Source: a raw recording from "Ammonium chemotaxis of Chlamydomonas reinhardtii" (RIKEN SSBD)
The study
Petri dish assays of ammonium chemotaxis in a swimming green alga, using wild-type strains, motility, phototaxis and ammonium-transport mutants and AGG1 transgenic lines. Cells in ammonium-free liquid about 2 mm deep (10^6 cells/ml in the protocol) lie between two 20 mm agarose blocks, one with 21 mM NH4Cl and one with none, under even white light; a gradient develops by diffusion over 24 h.

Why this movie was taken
One of three similar series archived both as phototaxis mutant ptx1 (CC-2894) and as wild-type CC-125; a tag by the right column reads 4533 (CC-4533). The strain in each dish is unknown. Six dishes are seen from above. Bottom row: blocks at top and bottom, the ammonium block unmarked. Top row: no blocks, possibly a phototaxis assay under one-sided light. Green is the algae's own pigment and reflects local density, from movement or growth; single cells are not resolved. Frames 1, 2, 3, 5 and 9 are photos at 0.0, 3.2, 6.0, 12.1 and 24.6 h from setup, when blocks were added; the others are black. About 300 µm/pixel (estimated). Dishes were cropped, centred, rescaled and tiled; small shifts remain, and exposure, tint and glare vary.

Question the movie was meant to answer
Does the distribution of algae in each dish change over about a day, and if so, when and where, with and without blocks?

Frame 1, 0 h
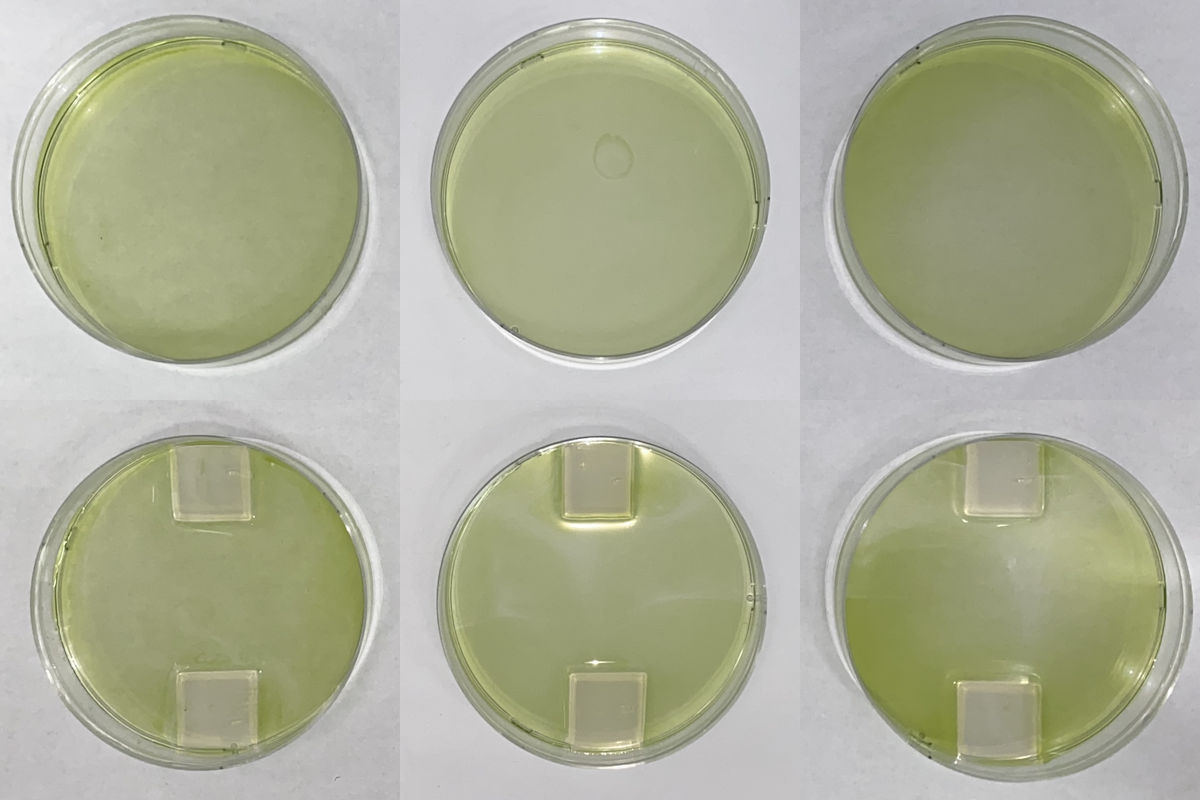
Each dish holds millions of *Chlamydomonas reinhardtii*, single-celled algae that swim with two cilia, and their chlorophyll reports local density. From other work, these cells swim at roughly 100 µm/s, steer by light using an eyespot and channelrhodopsins, and take up ammonium as a preferred nitrogen source. In ptx1 mutants, the two cilia lack their normal difference in calcium response, so phototactic turning fails; whether these dishes hold ptx1 or wild type is unknown.

The experiment asks whether cells gather where ammonium leaks from one of the two agarose blocks. Ammonium should spread only about 2 cm in a day, against a gap of roughly 4 cm, so a gradient can persist while cells could cross the dish in minutes.

At setup, the algae occupy the liquid throughout all six dishes, and the blocks remain pale and free of cells. No dish shows a clear band facing one block, as expected before a gradient forms. The populations are not perfectly even: pigment looks denser along one side of the lower left and both right-hand dishes. Cells may have drifted or swum there during handling, but uneven liquid depth or lighting could look the same, so this is the baseline for later comparisons.

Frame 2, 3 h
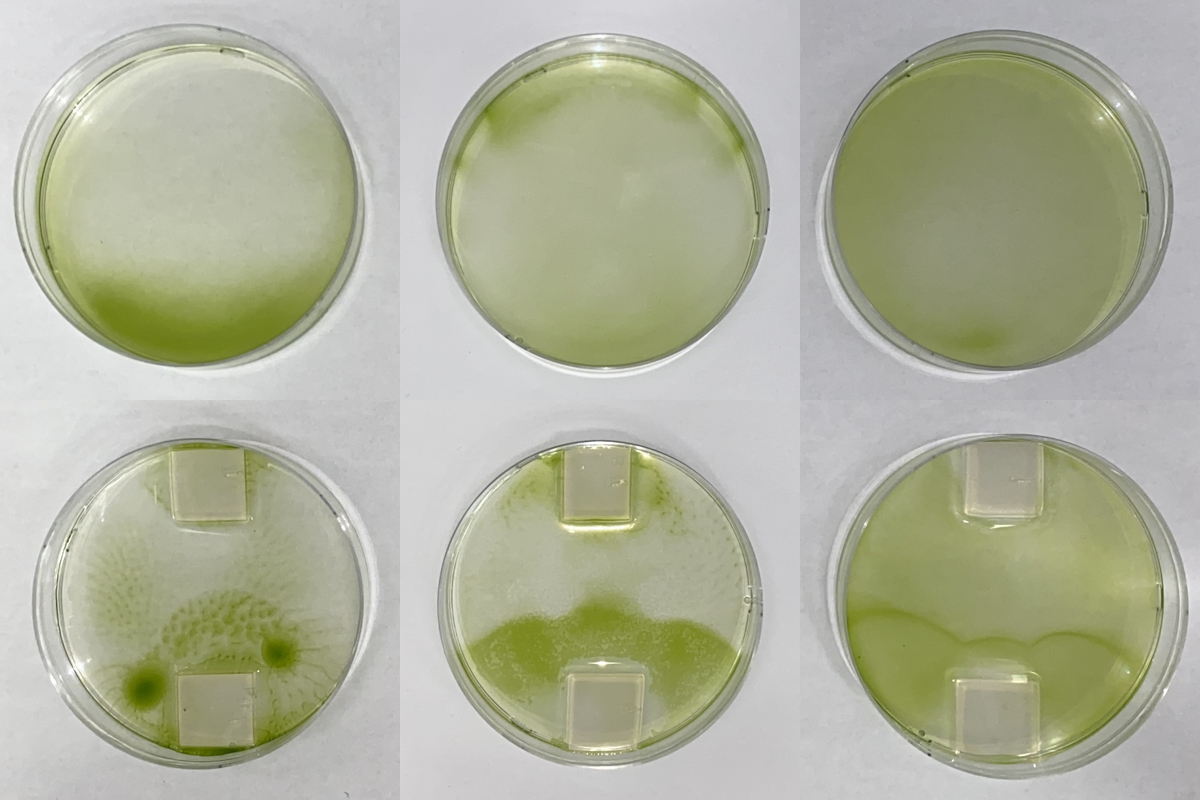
Swimming has redistributed the algae: most of the left and centre block dishes has cleared while dense patches formed, too much change for growth within 3 h. In all three block dishes, the cells now organise around the lower block. The left dish has two dense clusters flanking it and a speckled arc ahead of it, the centre dish a broad scalloped mass, and the right dish only a thin scalloped line in a still-green population. These boundaries lie roughly 1-2 cm from the block. Diffusion would typically carry ammonium only about 0.7 cm in this time, so cells either sense a very dilute leading edge or ammonium has been spread partly by flow. The lower block is probably the source; smaller groups beside the upper block in the left and centre dishes make that less certain.

The speckles resemble bioconvection, in which crowded upward swimmers sink as plumes. Flow may also shape the lobes.

Without blocks, the left population packs along one side, probably by phototaxis, the centre gathers weakly at the opposite edge, and the right stays nearly even apart from a small faint patch at the wall. Light could therefore also bias the block dishes.

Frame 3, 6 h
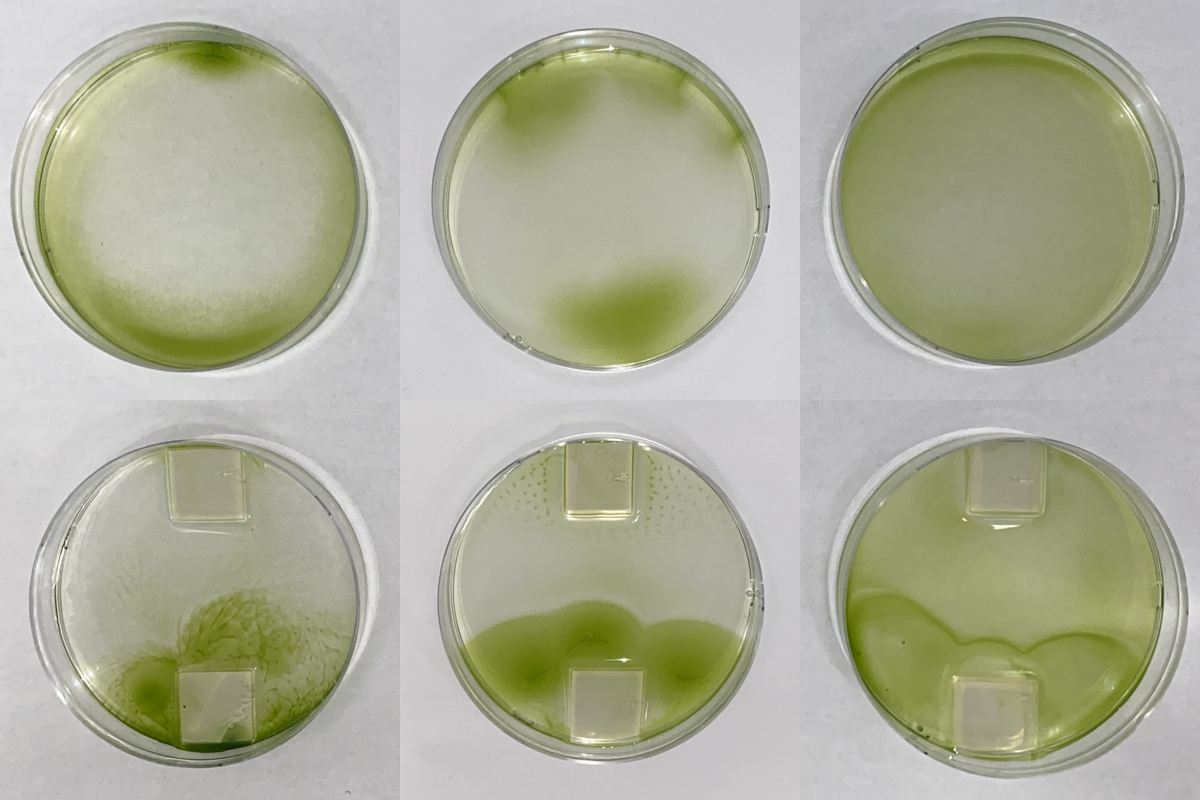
The algae keep their bias toward the lower block while the populations without blocks rearrange, so swimming is still setting the pattern. In the left block dish, cells leave the open half, the right-hand cluster dissolves, and the arc condenses into a streaked mass against the block. In the centre dish, cells abandon more of the open half and pack into three dense cores within a smoother lobed mass; the right keeps its thin line in a still-green population.

Those two lobed fronts shift by no more than about 3 mm. Diffusion should have carried ammonium only some 3-6 mm farther, so this stillness is a weak test of what holds them. A slightly denser NH4Cl solution may have spread early as a flow, with cells gathering at its limits. Beside the centre dish's upper block, cells now form regularly spaced dots, strengthening the case for bioconvection.

Without blocks, the left population now lines the wall and adds a patch opposite its earlier band, and the centre splits between opposite sides. This weakens my earlier reading of simple one-way phototaxis; opposing light responses, changing light or convection could explain it. The right population also starts to gather, as a thin crescent along the wall opposite its earlier patch, which fades.

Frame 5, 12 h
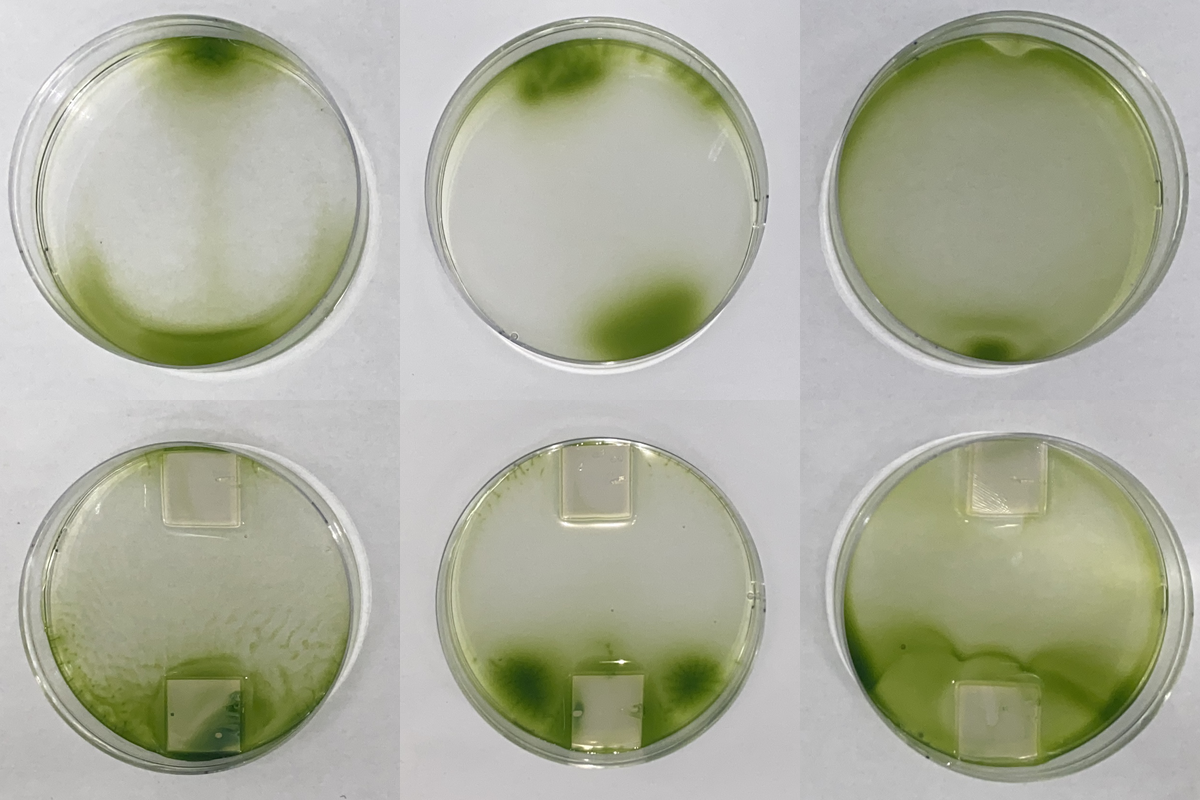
Swimming and probably flow keep reshaping the populations, and the three block dishes now diverge. In the left dish, the streaked mass ahead of the block breaks up: cells spread sideways as fine ripples and wall-lining clumps, and dense pigment builds up at or beneath the lower block. The open half stays as clear as before, so the bias toward that block persists. A steeper pull close to the block, or altered convection, could dissolve the mass. In the centre dish, cells abandon the middle lobe and condense into two clusters flanking the lower block, while most dots near the upper block vanish.

The right dish responds late: cells thicken along and outside the scalloped line and at both side walls as the open half thins. The line draws back slightly toward the block, so cells are not simply tracking outward diffusion. Growth may now add pigment, but local clearing requires movement.

Without blocks, cells concentrate at opposite walls. In the left dish a faint strand of cells links the two gatherings, a sign of swimming or flow between them. Even the right population now forms a small dense patch facing a broad crescent on the opposite wall. Gathering at the walls therefore needs no ammonium block; the scalloped boundary around the lower block remains better evidence for its influence.

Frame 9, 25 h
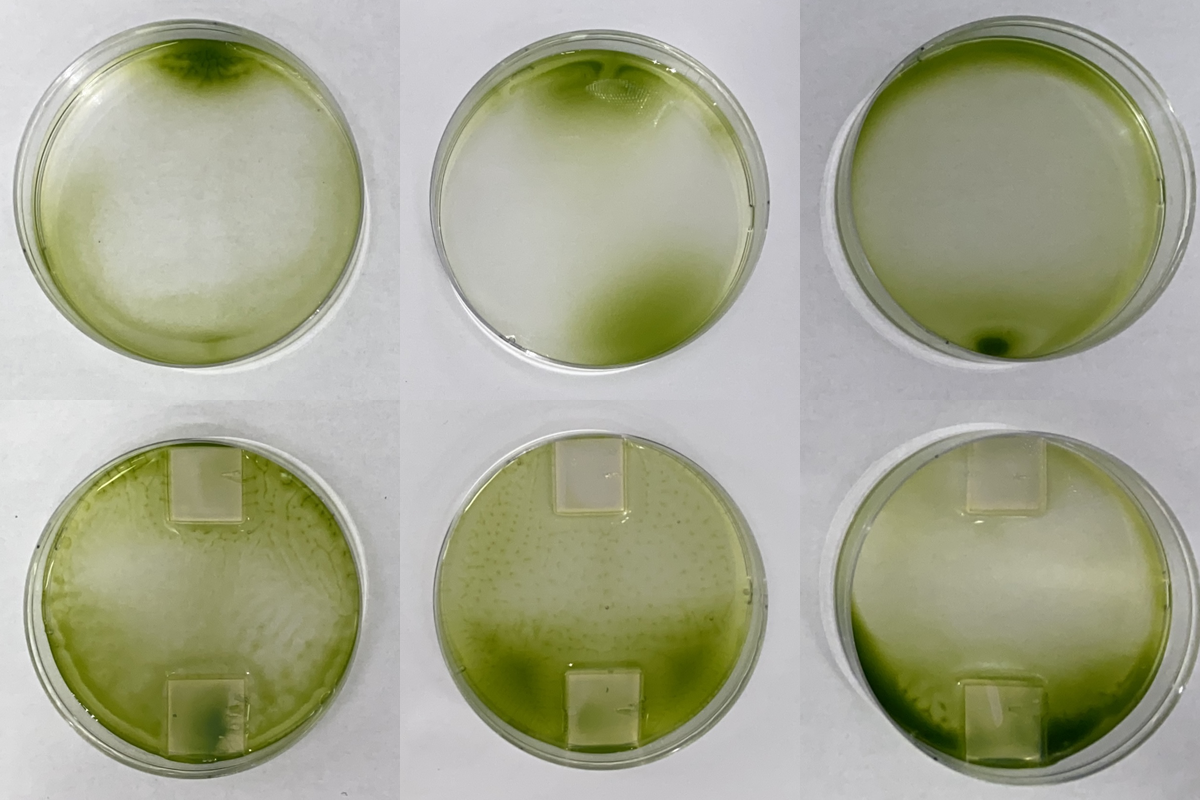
The algae in the left and centre block dishes reoccupy the open half, while those in the right dish tighten their hold on the lower block. In the left dish, cells now occupy much of the rim and form dots and fine streaks around the upper block. In the centre dish, the two flanking clusters blur and evenly spaced dots cross the formerly clear half, as bioconvection would produce, yet the half beside the lower block remains much the denser. That convection could stir ammonium, and uptake could deplete it, probably flattening the gradient faster than diffusion alone. Responsiveness could also change: in other work, cells kept in light without nitrogen become gametes that ignore ammonium [PMC4844308], and chemotaxis follows a daily rhythm.

In the right dish, the scalloped line is gone and cells pack into dense, partly clumped wall crescents flanking the lower block, so that line was transient although the bias persists.

Without blocks, the left population shifts its weight: the broad wall band thins while the patch on the opposite wall becomes the densest. The centre patches spread, and the right population darkens both its patch and the facing crescent. Loosening is therefore not purely an ammonium effect. The left and centre block dishes gain pigment in both halves, while dishes without blocks gain little, which fits ammonium-fed growth, though spreading out of dense packs and exposure also affect this reading.

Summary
*Chlamydomonas* cells swim freely through shallow liquid, so light, chemicals and flow can all reshape the population, and chlorophyll shows where cells gather. At 0 h the algae fill all six dishes. By 3 h the left and centre block dishes have largely cleared away from the lower block, where cells form clusters, speckles or a lobed mass; the right dish shows only a thin scalloped line. At 6 h the bias persists and the centre mass packs into three cores. At 12 h the left population breaks up its mass near the block while the open half stays clear, the centre condenses into two clusters flanking the block, and the right begins to gather. By 25 h cells occupy much of the left and centre dishes again, with more pigment in both halves, while the right population packs into wall crescents beside the lower block. Without blocks, cells also gather at walls, often opposite ones. Swimming and probably bioconvection drive most of this; growth probably adds pigment later in the left and centre block dishes. Ammonium attraction that weakens as the gradient flattens would fit those two dishes, but not the right.

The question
Yes: the algae redistribute in all six dishes. With blocks, they favour the lower block by 3-6 h in the left and centre dishes and by 12-25 h in the right; by 25 h the first two have loosened, though the centre stays denser beside that block. Without blocks, left and centre populations shift by 3 h and occupy opposite sides at 6-12 h; the right changes slowly, from a faint patch at 3 h and a thin wall crescent at 6 h to a dense patch and facing crescent at 25 h. The movie answers when and where clearly, within its sampling times, but the cause only partly. The shared bias, repeated in two sister series, makes the lower block the probable ammonium source, yet that block is unmarked, strains are unknown, and cells gather at the same walls without any block. Strain identity may matter little for ammonium: in another assay *ptx1* follows ammonium normally despite poor phototaxis [PMC11621555].

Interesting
1. Centre and right block populations share similar three-lobed boundaries, already 1-2 cm from the block at 3 h, farther than the roughly 0.7 cm typical of diffusion, and they advance little afterwards. Dense NH4Cl solution may have spread along the bottom as a flow (moderate to low confidence); a very low sensing threshold is the main alternative. Dye in the block, density-matched liquid and an NaCl block would test this.

2. Cells form regularly spaced dots or speckles across open liquid only in the left and centre block dishes here; dense cells in the right block dish clump at 25 h, and in the sister series the centre population without blocks makes dots near one wall. Plumes of upward swimmers are likely and do not require a block, so local crowding, liquid depth or strain may set where they appear. Side-view imaging, matched depths and two ammonium-free blocks would help separate these.

3. The right-hand populations respond slowly both with and without blocks. If they share a strain, weaker steering or slower swimming could explain both, rather than an ammonium-specific defect (low confidence; light or handling could differ). Slow swimming alone is less likely, since a mutant 58% slower than wild type still had normal ammonium chemotaxis in other work [PMC11621555]. Single-cell tracking of speed and turning, in darkness and under controlled light, would test this using identified strains in randomised positions.

